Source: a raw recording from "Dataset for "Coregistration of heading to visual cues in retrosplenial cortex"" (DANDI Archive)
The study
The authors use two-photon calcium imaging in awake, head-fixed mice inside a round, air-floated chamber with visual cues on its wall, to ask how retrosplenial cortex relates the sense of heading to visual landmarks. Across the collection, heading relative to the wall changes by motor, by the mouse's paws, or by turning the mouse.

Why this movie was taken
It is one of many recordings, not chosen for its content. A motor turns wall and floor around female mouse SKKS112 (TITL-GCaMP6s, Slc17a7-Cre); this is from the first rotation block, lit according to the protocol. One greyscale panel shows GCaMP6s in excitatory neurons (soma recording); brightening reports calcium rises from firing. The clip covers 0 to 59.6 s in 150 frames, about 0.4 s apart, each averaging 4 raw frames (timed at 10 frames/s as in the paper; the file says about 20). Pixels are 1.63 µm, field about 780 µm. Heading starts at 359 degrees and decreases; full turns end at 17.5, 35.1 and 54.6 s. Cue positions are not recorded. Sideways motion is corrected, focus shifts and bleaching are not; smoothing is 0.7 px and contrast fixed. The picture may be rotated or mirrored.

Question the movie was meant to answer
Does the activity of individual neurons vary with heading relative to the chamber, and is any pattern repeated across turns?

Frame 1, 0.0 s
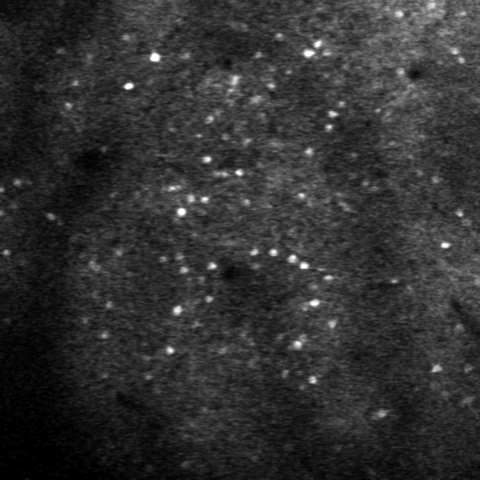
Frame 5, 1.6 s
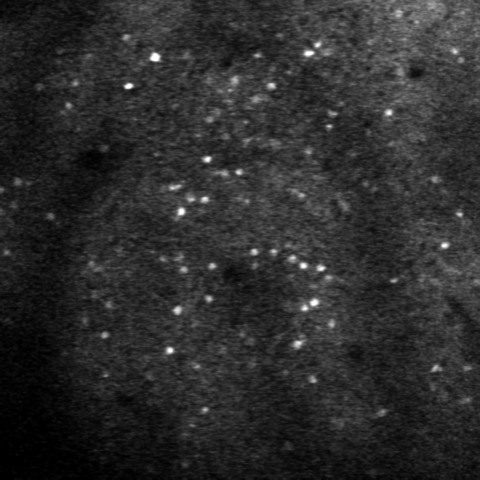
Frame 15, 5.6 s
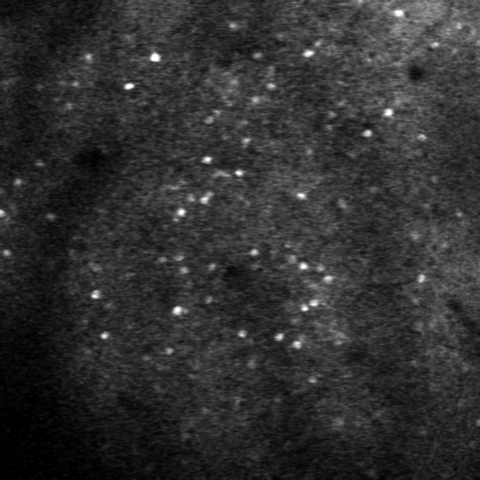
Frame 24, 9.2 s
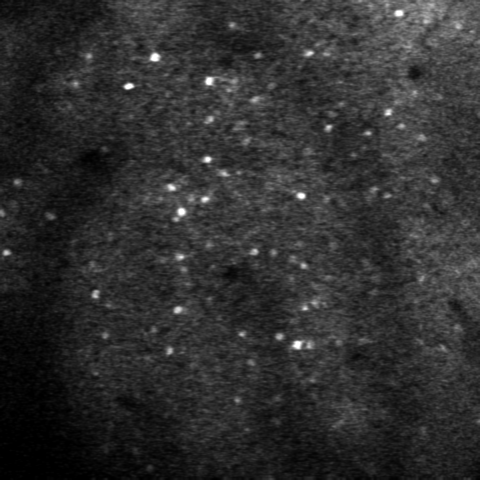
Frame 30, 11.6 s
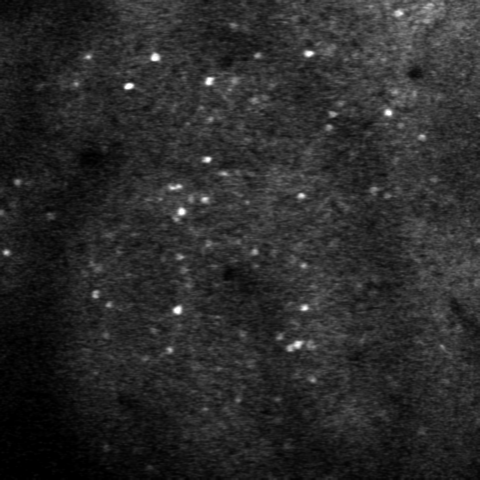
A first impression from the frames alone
The active ensemble may alternate between successive turns, repeating every two turns. Four passages through the starting heading can be compared. Frames show that those at 0.0 and 36.0 s share many cells: four neighbouring arc somata, both members of the upper pair, a soma far below and left of the central shadow, and a soma near the elongated vessel shadow. Those near 18.4 and 54.4-56 s share a different set: only one member of the upper pair, the brighter compact cluster, the diagonal line, and one bright arc soma without its inner neighbours. The earlier notes compared turn one with turn three, but not the second start with the fourth. Pure heading tuning predicts four similar states. Inference: a population signal could combine heading with turn count or elapsed time, or a slow internal state of roughly 36-39 s could happen to span two turns. Each state repeats only once, so chance and focus remain serious alternatives. Across all somata the average match between turns was no better than shifted controls.

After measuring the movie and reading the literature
Cell firing order recurs after about 39 seconds
In one mouse whose surroundings were rotated, retrosplenial cells became active group after group in an order that began again about 39 seconds later, roughly two recorded turns, and a second recording of the same cells showed the same order, but a mistimed heading record could explain why it misses every single turn.

The first reader saw that the active cells when the chamber passes its starting heading look alike on every second passage, and proposed alternation between turns. The pixels partly bear this out. The first and third passages match well (+0.25 to +0.29), the second and fourth weakly (+0.05 to +0.11), and neighbouring passages are dissimilar.

Over the whole clip cells do not switch between two sets. They become active group after group, and the order begins again about 39 s later, 2.1-2.2 recorded turns. Similarity at one turn is negative. All four image halves give the same lag, and reverse-order matches, expected from one moving focus axis, are absent. But only about the first half of the order is seen twice, and a strict null leaves this clip borderline (p = 0.064).

The main support is another recording of the same mouse and field. Reading it with this movie's cell positions gives two forward ridges about 41 s apart: the same cells, the same order, nearly the same pace. None of 300 strict surrogates matched this, although that recording's own recurrence is not significant alone (p = 0.19). None of three other mice shows it convincingly. The claim is thus two of five motor recordings, one mouse of four.

Averaging four frames to 0.4 s and 0.7 px smoothing cannot create a 39 s delay, and movies processed alike lack it. The one-minute excerpt, however, allows only one and a half periods, so slow drifts can mimic a cycle, and correlations were centred within it. The cell-free background recurs weakly at the same lag, and depth was not matched.

The cause is untested. The dullest reading is a heading trace about twice too fast relative to frames: the record itself notes 20 versus 10 frames/s. Against that, recorded speed fits the stated 3-7 rpm and a 39 s turn would not. Image rotation in the mouse-turned movie agrees with its heading, but that heading may come from the image. Otherwise an internal compass may run at about half speed, or a slow sequence may run independently; both recordings share one speed, so these cannot be separated. A ring shape was not demonstrated.

The source paper averages single-turn trials and, in passages read, reports no such sequence. Entorhinal minute-scale sequences are the nearest result; thalamic compass cells under-read rotation only slightly.

Next: check raw heading timestamps, then whether the period scales with speed and persists in the rests.

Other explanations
1. Heading time base wrong by about two (~40%). For: the file says about 20 frames/s, the paper 10; the mouse-turned movie takes 35.2 s per turn, twice the motor's 17.5 s; no one-turn peak here. Against: recorded turns are 3.4 rpm, inside the stated 3-7 rpm, whereas 39 s would be 1.5 rpm; the lag is 39, not 35, s. In rec_16005714 the scan-noise axis turns 632 degrees while heading turns 628, and 35.2 s per turn respects the 2 rpm limit only at 10 frames/s. But that heading may come from image derotation, so it does not test the motor trace.
2. Half-speed internal compass (~22%). For: ordered, preserved cell relations. Against: first block is lit with cues, and the under-reading I found in print is only a few degrees/s. These cells were not shown to be heading cells.
3. Slow sequence unrelated to rotation (~18%). For: similar period in seconds. Against: nearly equal rotation speed in both recordings, so seconds and turns cannot be separated.
4. Focus. One depth axis would predict reverse-order matches, which are absent. Against my reading: the cell-free background shows a weak recurrence at the same lag (+0.03 at 40 s in main, +0.03 at 39 s in rec_16005717), possibly neuropil or unresolved cells, and this movie has abrupt state changes near 34-45 s that could include focus steps. Frames were not depth-matched.
5. Chance similarity of slow signals. Viable for each clip alone (p = 0.064 and 0.19); poor for the cross-recording match (0/300).
6. Walking or arousal. Not recorded; arousal alone would be expected to give synchronous blocks as in rec_16005721.
7. Turn counting. Nothing favours it over elapsed time.

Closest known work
NEAREST: PMC10781645 (opened): ultraslow oscillatory sequences in mouse medial entorhinal cortex, tens of seconds to minutes. Same: ordered, recurring sequence over much of the population. Differs: darkness, free wheel running, entorhinal; not found in parasubiculum or visual cortex; retrosplenial cortex is not among the regions in the passages read. Left as new: a recurring order in retrosplenial cortex during lit chamber rotation, in one mouse and two clips.
PMC9770022 (opened): rat thalamic head-direction cells under-read passive rotation by about 4-5 degrees/s, also in light. Differs: small error, physically rotated animal, thalamus.
PMC10060160 (opened): thalamic head-direction population dynamics and drift around cue changes. Differs: brain region, and cue shifts or darkness.
PMC10082791 (opened): source study; one-turn heading tuning averaged over trials.
PMC9761682 (abstract only): retrosplenial multidirectional code in symmetric environments, the opposite of one peak per two turns.
PMC10932540 (abstract only): coordinated thalamic and retrosplenial head-direction representations.
PMC5557927 (abstract only): retrosplenial sequences during movement, resembling place cells.

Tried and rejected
One-turn heading locking as main organiser of this clip: rejected, -0.18 at one turn. Minority of heading-locked cells not excluded.
Two fixed alternating ensembles: not supported, the ridge is continuous.
Focus as sole cause: not favoured, no reverse-order ridge, but depth was not matched.
Phase from the first two principal components: failed to show a full ring (0.42 cycles in main, 1.5 in rec_16005717), so a ring shape is not demonstrated.
Translation-only registration failed; rotation search used. Some local patches still match poorly (down to 0.22).
Left-half cells alone peak at the -34.8 s rather than the 6.4 s ridge; both belong to the same cycle.
Decoding the order in the mouse-turned movie: inconclusive; best +0.8 cycles/turn at 0.093, -0.4 nearly as good, permutation 99% 0.090, shading rotates. Pairwise preservation there is weak (r = 0.05).
One-turn locking in rec_16005681: +0.04, p = 0.10, too weak to validate the heading timing.
Cell-shift null alone: too lenient for correlated cells; component-shift null added.
Not run: per-cell counts, depth-matched frames, significance of the 720-degree against the 39 s fold.

